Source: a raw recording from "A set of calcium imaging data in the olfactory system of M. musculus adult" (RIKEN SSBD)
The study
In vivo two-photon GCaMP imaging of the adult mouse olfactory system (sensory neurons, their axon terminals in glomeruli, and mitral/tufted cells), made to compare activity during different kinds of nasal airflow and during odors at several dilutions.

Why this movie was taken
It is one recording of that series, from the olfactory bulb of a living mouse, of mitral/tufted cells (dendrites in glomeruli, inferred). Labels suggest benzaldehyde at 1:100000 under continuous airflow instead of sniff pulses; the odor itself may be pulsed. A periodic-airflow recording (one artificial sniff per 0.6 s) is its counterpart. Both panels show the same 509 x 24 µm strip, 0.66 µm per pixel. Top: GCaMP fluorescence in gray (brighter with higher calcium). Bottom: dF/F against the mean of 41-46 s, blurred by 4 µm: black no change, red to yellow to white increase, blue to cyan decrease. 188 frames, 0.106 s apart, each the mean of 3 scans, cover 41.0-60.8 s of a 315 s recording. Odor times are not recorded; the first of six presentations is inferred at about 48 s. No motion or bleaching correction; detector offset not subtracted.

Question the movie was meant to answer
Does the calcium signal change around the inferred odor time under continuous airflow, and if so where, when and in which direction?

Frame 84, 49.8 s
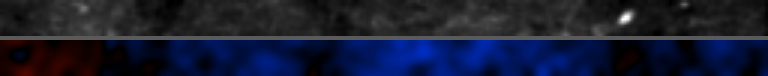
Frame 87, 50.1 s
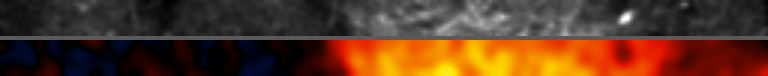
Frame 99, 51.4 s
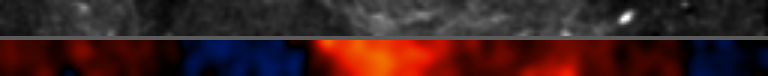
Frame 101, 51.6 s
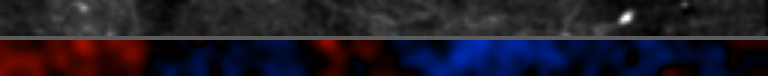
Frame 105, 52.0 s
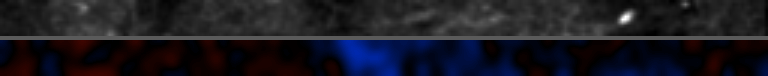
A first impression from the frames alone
The odor bout has two pulses about 0.6 s apart although airflow is continuous. Seen: the fibre-rich signal peaks near 50.3 s (about 135%), sags to about 70%, and recovers at 51.0 s. The second patch pulses with it (36%, then 30%) and the first patch dips at both peaks. Background: continuous flow should remove sniff pulses, yet the spacing is close to the 0.6 s of the periodic condition. Inference: an intrinsic excitation-inhibition cycle in the bulb, residual breathing that moves air or tissue, respiration-linked central input, or a pulsed odor valve. The mirrored sign in the first patch argues against uniform motion or illumination change. Two pulses cannot define a rhythm.

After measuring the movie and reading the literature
Steady-air odor response has two sniff-spaced pulses
In the one steady-airflow odor response available, a patch of mouse olfactory bulb brightened twice about 0.6 s apart, much as it did in one recording with artificial sniffs, most likely because the odor came in sniff-timed puffs, which could not be tested.

The test that would settle the cause cannot be run. There is no record of the odor valve, airflow or breathing, and only one odor bout under continuous airflow was available. What follows rests on 1 of 1 bouts, with one periodic-airflow bout for comparison.

The two pulses are real. Calcium in the right half of the fibre-rich region rises to 133% at 50.36 s, falls to 54% and returns to 116% at 50.97 s; outside the bout the fibres never exceed 13%. The second patch rises with them, and the first patch dips at both peaks and recovers between. This mirrored behaviour is absent at all 146 other lags tested. Movement, saturation and repeated frames do not explain it, and averaging three scans cannot make opposite changes in neighbouring places.

Steady air does seem to have removed the sniff rhythm. Before odor, the first patch and fibres lack the 0.6 s oscillation that is large in the periodic movie, and added test waves of 3-4% would have been detected there. In the second patch and far right the test is too weak to say.

The odor bout nevertheless resembles the sniff-paced one: similar height, trough and duration, and r = 0.98-0.99 in fibres after a 1.22 s shift. The simplest reading is that odor was puffed at about sniff spacing into steady air, which the record allows. I put this at 78%, not higher, because the match is imperfect. The interval is probably longer, 0.636 against 0.560 s (difference 0.076 s, 95% 0.000 to 0.148), an 8% stretch improves the fit, and the right-hand region is weaker and fades more. In the periodic movie the second patch also lags the fibres. A bulbar cycle started by one long odor step, or an odor-gated respiratory input, therefore stays possible, though neither would readily give a bout so like the sniff-paced one that stops after two pulses.

The first patch's dips are consistent with lateral inhibition, but inhibition was not tested.

The nearest paper opened is PMC3027679, in which continuous odor-free nasal airflow induced no slow rhythm in rat bulb; the flat pre-odor background here agrees. The probable source, Iwata, Kiyonari and Imai 2017, was seen only as a citation; the file name suggests Figure 7 or S7. What is left as new is the shape of one bout, which a valve trace could make entirely ordinary. Aligning all six presentations to that trace would decide it.

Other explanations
1. Intrinsic excitation-inhibition cycle started by one long odor step, about 9%. For: interval not exactly that of the periodic movie; second pulse a little smaller; external tufted cells burst at theta frequency (Hayar 2004, a citation seen in PMC13116878). Against: similar size, depth and duration to the sniff-paced bout; no third cycle. Not excluded.
2. Breathing of the animal, or respiration-linked central input gated by odor, about 6%. For: interval slightly off the sniff clock; weak pre-odor peak near 1.9 Hz in right fibres. Against: that peak (0.52 s) lies outside the measured 0.584-0.692 s, and mean motion is under 0.1 um. No breathing trace, so not excluded.
3. Residual sniff-like airflow in the nose, about 4%. Against: none detected before odor in the first patch down to 3% or in fibres down to 4%. The same test is weak for the second patch and the right region (38% and 57% detection at 3%), so absence there is not shown.
4. Mislabelled trial, about 2%. Against: the sniff rhythm is present in one movie and absent in the other.
5. Motion, display or averaging artefact, about 1%: opposite-sign regions, stable spot, no repeated frames.

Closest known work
Nearest: PMC3027679 (opened): in rats, continuous deodorized nasal airflow at 200-800 ml/min never induced a slow LFP rhythm. Same: steady air brings no sniff rhythm before odor. Differs: rat, electrophysiology, no odor in that test. Left as new: only the two-pulse shape of one odor bout in steady air, which a pulsed valve would make ordinary.
PMC11001298 (opened): constant carrier flow with fluctuating odor, mouse bulb calcium imaging. Differs: the animals sniff or are artificially sniffed at 2-8 Hz.
PMC3432043 (opened): discusses a mainly peripheral origin of the slow bulbar rhythm. Differs: freely breathing rats, intracellular.
PMC6597857 (opened): artificial inhalation with two-photon mitral/tufted imaging; suppression seen but rare. Differs: one inhalation per 4 s.
PMC7378796 (opened): sniff-locked GCaMP6f signals; cites Iwata 2017.
PMC12506969 (opened): airflow sensing; cites Iwata 2017.
PMC8127944 (opened; only an abstract passage returned): mitral/tufted responses to plumes.
PMC13116878 (opened): cites Iwata 2017 and Hayar 2004.

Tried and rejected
- Motion, repeated frames, saturation: rejected as causes.
- Hidden 0.6 s rhythm before odor: not found. Injection shows good sensitivity in first patch and fibres, poor in the second patch and right region.
- Exact copy of the periodic bout: dropped. An 8% stretch fits better, and the right-hand region differs in size.
- My earlier statement that the interval difference lies within sampling error: withdrawn; it is borderline (P = 0.03, one bout each).
- Light spill as sole cause of the second patch: unlikely.
- Ringing after the bout: none seen.
- Source text: searches 7, 9 and 11 did not return Iwata 2017; a last search was refused.

